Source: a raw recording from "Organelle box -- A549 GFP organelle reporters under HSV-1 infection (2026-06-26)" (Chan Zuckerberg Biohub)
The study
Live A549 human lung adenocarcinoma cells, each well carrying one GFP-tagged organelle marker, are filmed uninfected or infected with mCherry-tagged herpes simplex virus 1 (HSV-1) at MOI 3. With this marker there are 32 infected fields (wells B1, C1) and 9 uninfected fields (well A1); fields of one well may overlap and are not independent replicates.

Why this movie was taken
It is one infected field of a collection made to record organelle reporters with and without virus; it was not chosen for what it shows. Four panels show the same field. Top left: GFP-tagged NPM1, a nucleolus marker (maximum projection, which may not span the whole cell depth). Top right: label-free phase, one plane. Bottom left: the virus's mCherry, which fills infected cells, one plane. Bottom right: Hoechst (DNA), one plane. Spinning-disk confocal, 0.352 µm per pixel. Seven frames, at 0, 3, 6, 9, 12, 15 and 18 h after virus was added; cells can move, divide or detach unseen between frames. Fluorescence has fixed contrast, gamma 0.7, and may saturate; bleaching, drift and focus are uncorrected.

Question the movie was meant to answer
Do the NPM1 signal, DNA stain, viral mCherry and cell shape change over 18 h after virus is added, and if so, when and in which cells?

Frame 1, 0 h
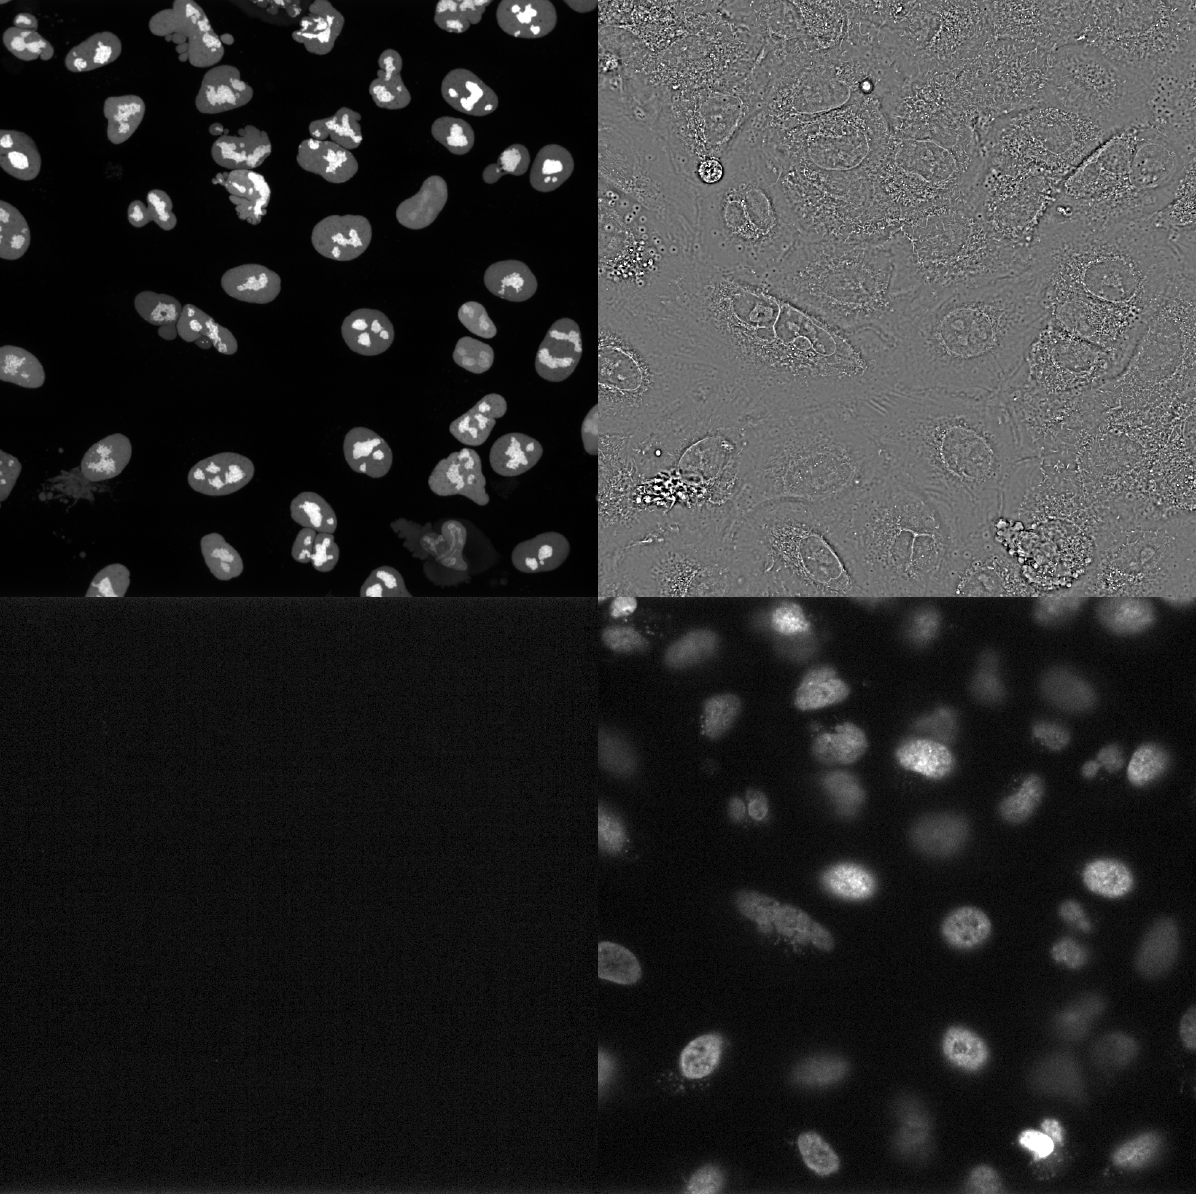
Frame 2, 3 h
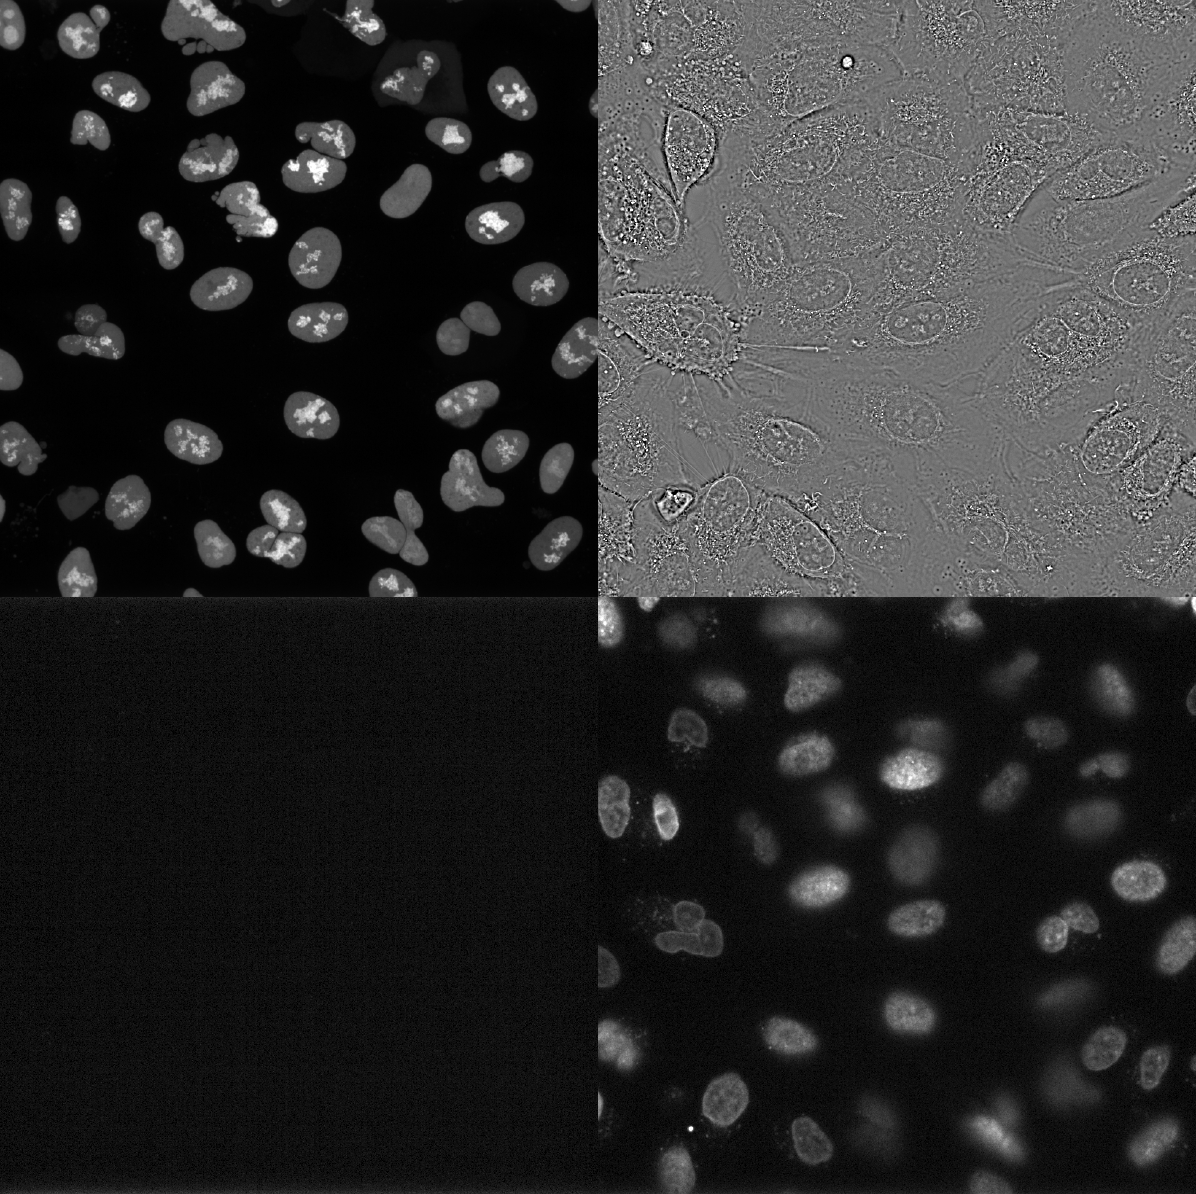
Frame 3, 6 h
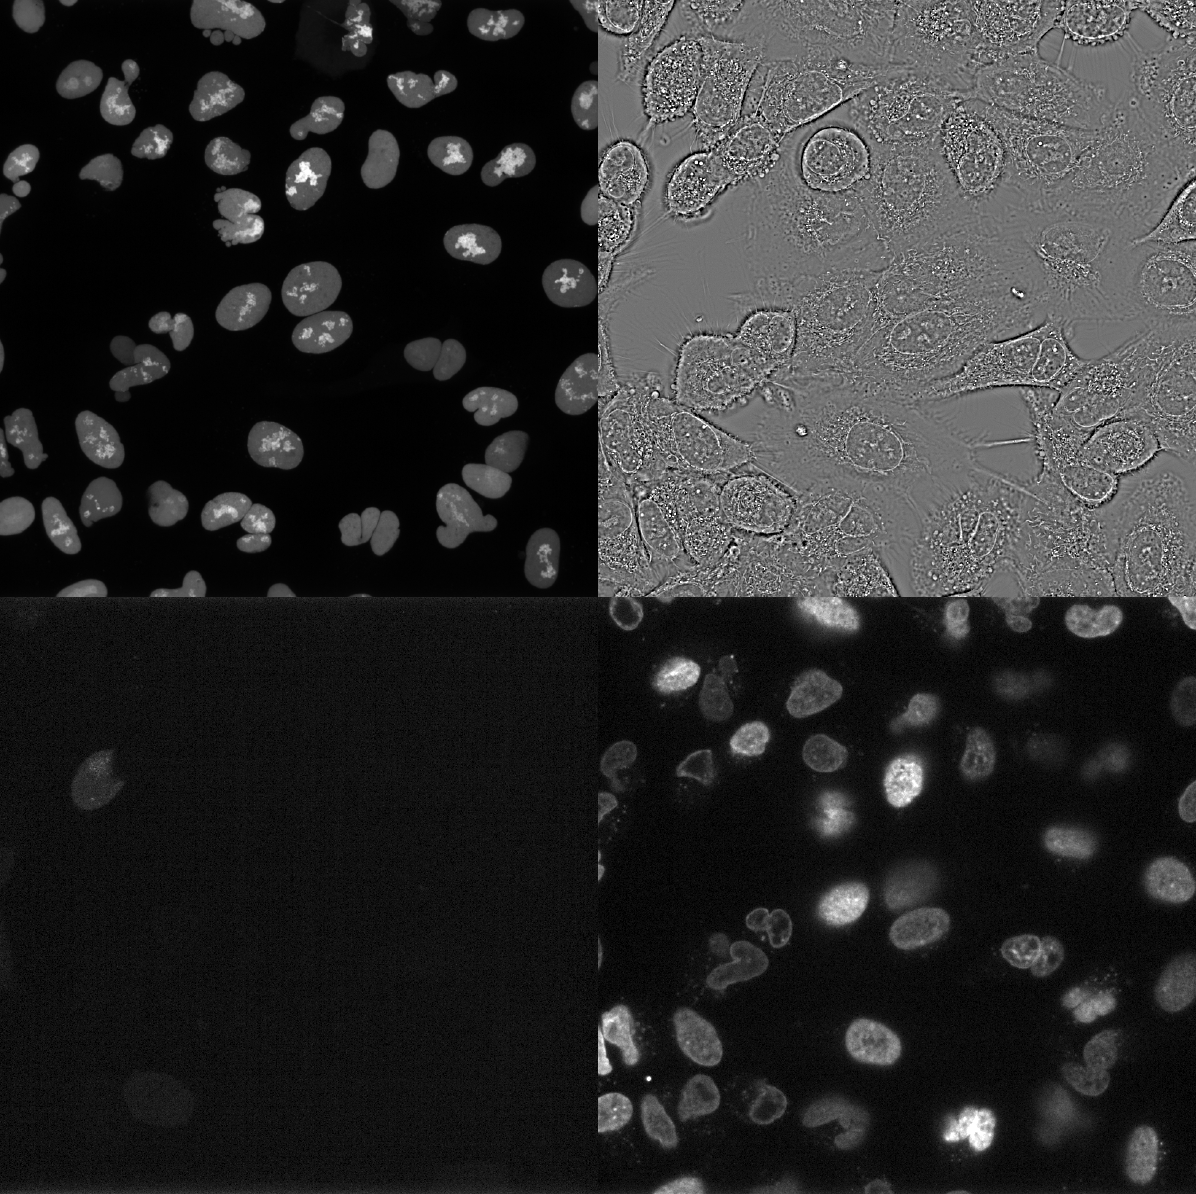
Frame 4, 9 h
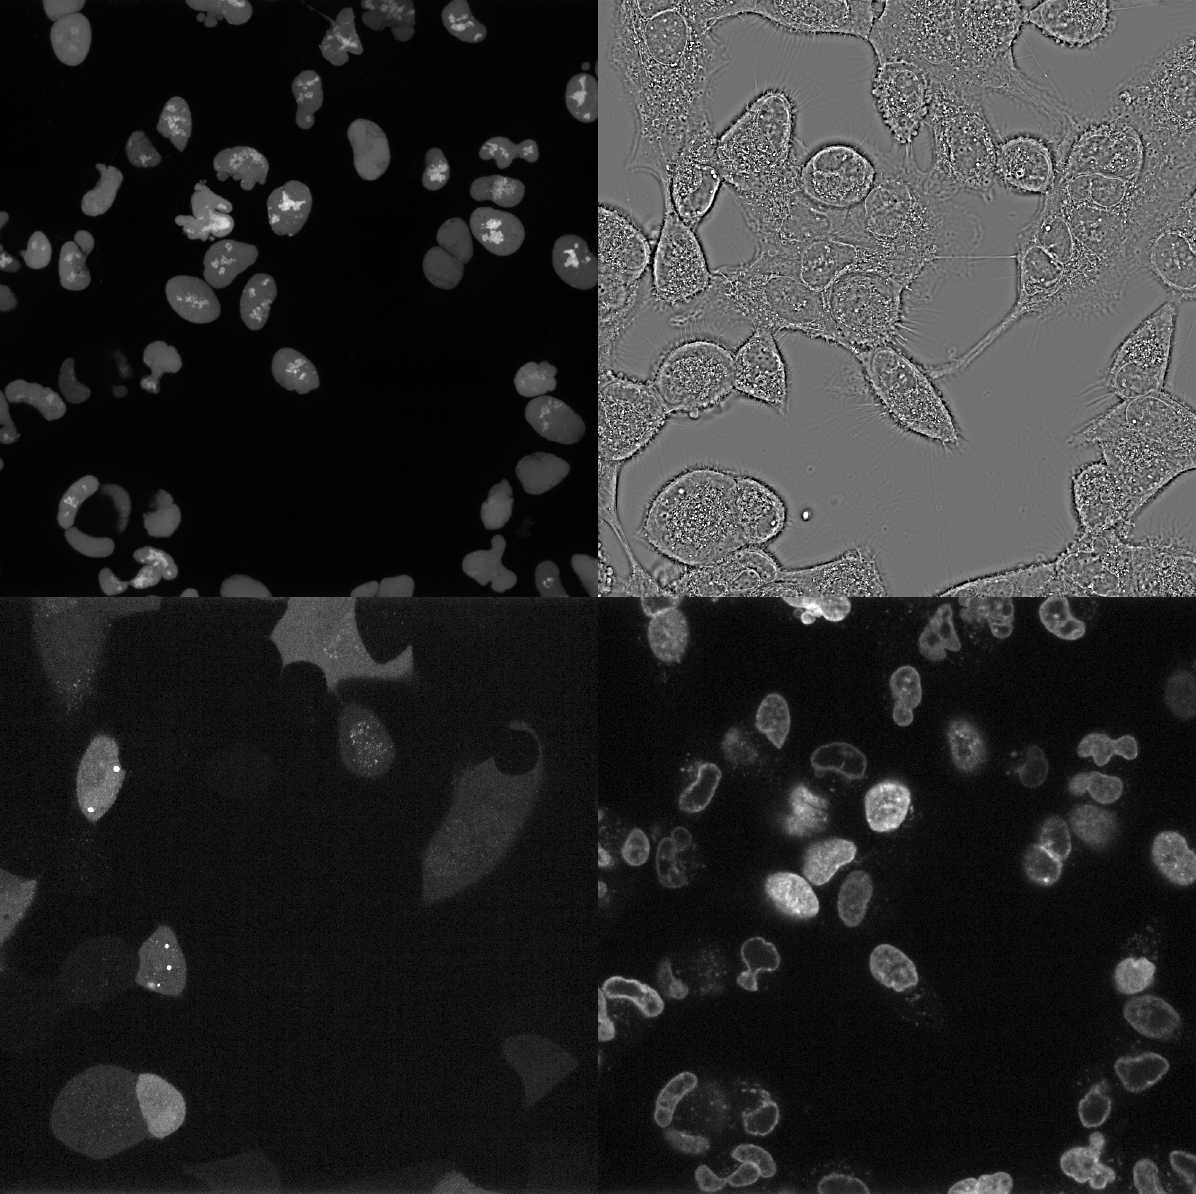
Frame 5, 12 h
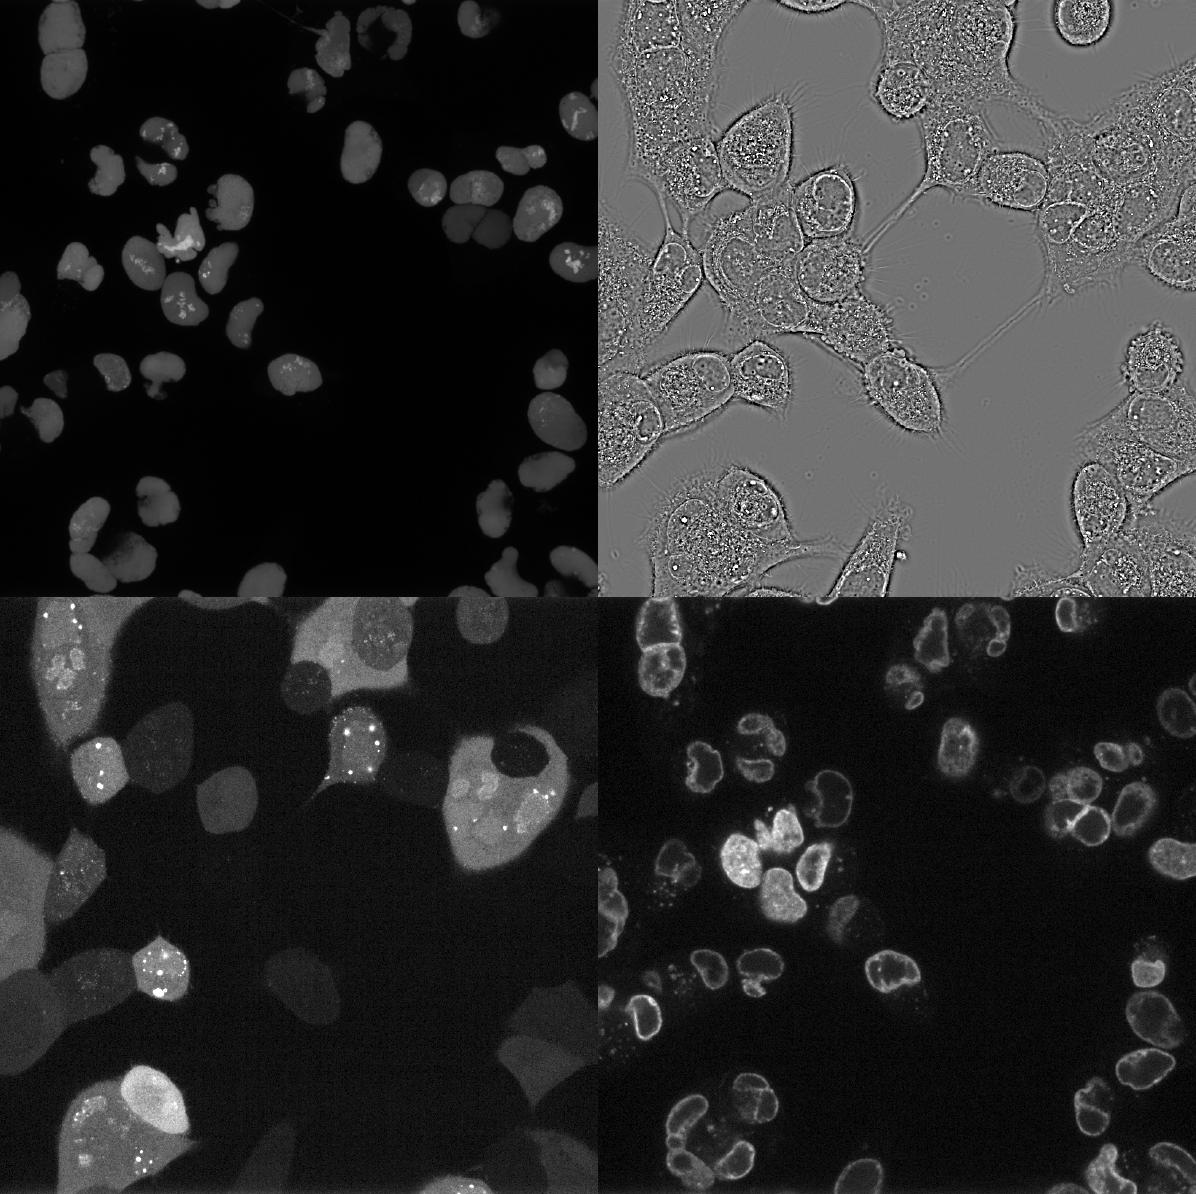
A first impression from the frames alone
Nucleoli loosen into granular clusters across the population before any viral mCherry is detectable. NPM1 bodies that were bright and compact at 0 h are dimmer and granular at 3 h, while mCherry is still absent. The earlier measurement put nucleolus-to-nucleoplasm contrast at about 4.6 falling to 3.2. Uninfected fields showed little or no matching change. NPM1 stays at the nucleolus, so this is a partial change of the granular component, distinct from the later full dispersal with rimmed chromatin. Inference: incoming virion components, immediate-early expression below mCherry detection, or a non-viral inoculum factor weakens NPM1's binding to rRNA. Because it is so widespread, it may be a response of the whole exposed population rather than a mark of cells that will express virus early.

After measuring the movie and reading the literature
Nucleoli fray within three hours of HSV-1
Three hours after herpes simplex virus was added, before its red marker could be seen, NPM1-labelled nucleoli had become ragged in 35 of 51 tracked nuclei that started with bright nucleoli, against 1 of 29 in the uninfected well; whether the virus itself or something else in the added fluid causes this is untested.

What could not be tested comes first: the dataset has no mock or inactivated inoculum, no immediate-early marker and no rRNA readout, and only one uninfected well. The early change is seen; its cause is inferred.

NPM1 marks the granular component, the outer part of the nucleolus where ribosomal subunits mature. At 0 h most nuclei hold bright, fairly smooth NPM1 bodies. At 3 h the same nuclei hold dimmer, ragged clusters, while viral mCherry is still at background. Among strictly paired nuclei that began with bright nucleoli, compactness fell clearly in 15/18 in this field, 8/9 in another B1 field and 12/24 in C1: 35/51 in all, against 1/29 uninfected. Fraying together with a contrast fall above 10% occurred in 32/51 and 0/29. Contrast in the main field fell from 4.39 to 3.12 with flat nucleoplasm, matching the first reader.

Some measurements go the other way. Contrast alone fell by more than 10% in 9/29 control nuclei, one control's unpaired ragged fraction rose from 23% to 44%, infected nucleoli were slightly less compact already at 0 h, and internal texture gave no consistent answer.

Imaging is an unlikely cause. GFP is a maximum projection, so flattening might separate lobes, but nuclear area barely changed and did not track fraying. Edge sharpness was constant, blur smooths nucleoli, bleaching leaves the ratio alone, and dimming does not reproduce the full loss of compactness. Changes along z remain unseen.

A smaller finding: among nuclei starting with weakly enriched nucleoli, 5/12 infected and 0/21 uninfected became nearly homogeneous by 3 h. Numbers are small and one match is doubtful.

The best explanation is early viral activity beginning the NPM1 dispersal completed by 12-18 h. Nearly all remaining nuclei are mCherry positive by 15 h, so a bystander response is not needed. A non-viral inoculum or handling effect is not excluded. Whether early loosening predicts mCherry onset stayed unanswered: 14 tracked cells showed no link. ICP22 acting on CDK9 is a speculative mechanism.

NPM1/B23 redistribution in HSV-1 is known, and UL24 is implicated. The nearest opened paper says B23 is not markedly affected until after 8-14 h. What is left as new is the fraying at 3 h; Calle 2008 could not be opened. Mock and UV-inactivated inoculum with dense imaging over 0-4 h would settle it.

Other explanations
1. Non-viral inoculum, medium or handling effect, about 25%. For: early, widespread, before mCherry; slight difference already at 0 h; record silent on mock treatment. Against: no recovery, runs on into full dispersal. Not excluded.
2. Projection, focus or nuclear flattening, about 2%. GFP is a maximum projection, so flattening could separate overlapping lobes. Against: nuclear area ratio 1.08, 1.03, 1.01 infected vs 1.00, 1.04, 1.04 control, and fraying does not track area change (main rho -0.07, p=0.8); edge sharpness constant; blur makes nucleoli smoother. Residual: changes along z cannot be seen.
3. Bleaching, saturation, display scaling, about 1%. Uniform bleaching leaves the ratio unchanged, and saturation at 0 h hides rather than creates the fall.
4. Change of cell mix, about 1% as whole explanation. It does move population medians (A1_0 3.53 to 2.32 and back), but not the paired count.
5. Dimming without shape change, about 1%. Dimming to 60% gives compactness 0.94 and 44% ragged; observed 0.86 and 82%. The ragged fractions use slightly different nucleus filters.
6. Bystander response of uninfected cells: not needed, not directly tested.

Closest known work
Nearest, PMC2885023 (opened): HSV-1 in HeLa, MOI 5, fixed cells. B23/NPM1 still delineates nucleoli at 7 h and is dispersed by 24 h; authors say B23.1 is not markedly affected until after 8-14 h. Same: eventual NPM1 loss. Left as new: live fraying of the NPM1 compartment at 3 h, before reporter signal.
PMC2346767 (Calle 2008, could not be opened): cited in PMC2885023 for B23 throughout the nucleus by 14 h.
PMC3019417 (opened): meeting abstract; UL24 involved in and sufficient for B23 redistribution. No timing or early intermediate.
PMC10723795 (opened at passages): CDK9 inhibitors disperse the granular component in 2-3 h; drug, no virus.
PMC7948757 (opened at passages): HSV-1 reporter timing; no nucleolus result in the passages.
PMC11494995 (opened): HSV-1 and Pol II CTD; search for nucleolus returned nothing.
PMC5722503 (opened at passages): Pol I inhibition lowers HSV-1 ICP0; no NPM1 morphology in passages.
PMC4169428 (abstract only): ICP22 inhibits CDK9.
PMC9412354 (abstract only): nucleolar destruction in KSHV reactivation; another virus.

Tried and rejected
Linking 3 h loosening to later mCherry per cell: chains to 9 h in 3, 2 and 14 cells; null in C1_6, underpowered elsewhere. High-pass texture: inconsistent between movies. Population contrast medians alone: unstable in control A1_0 because of cell mix. Contrast fall alone as criterion: also met by 9/29 control bright nuclei, so shape plus contrast was used. First pairing of the dim subset was not significant in C1_6; stricter pairing gave 5/12 vs 0/21, small and with one doubtful match. Searches for earlier reports of early HSV-1 NPM1 loosening found none.

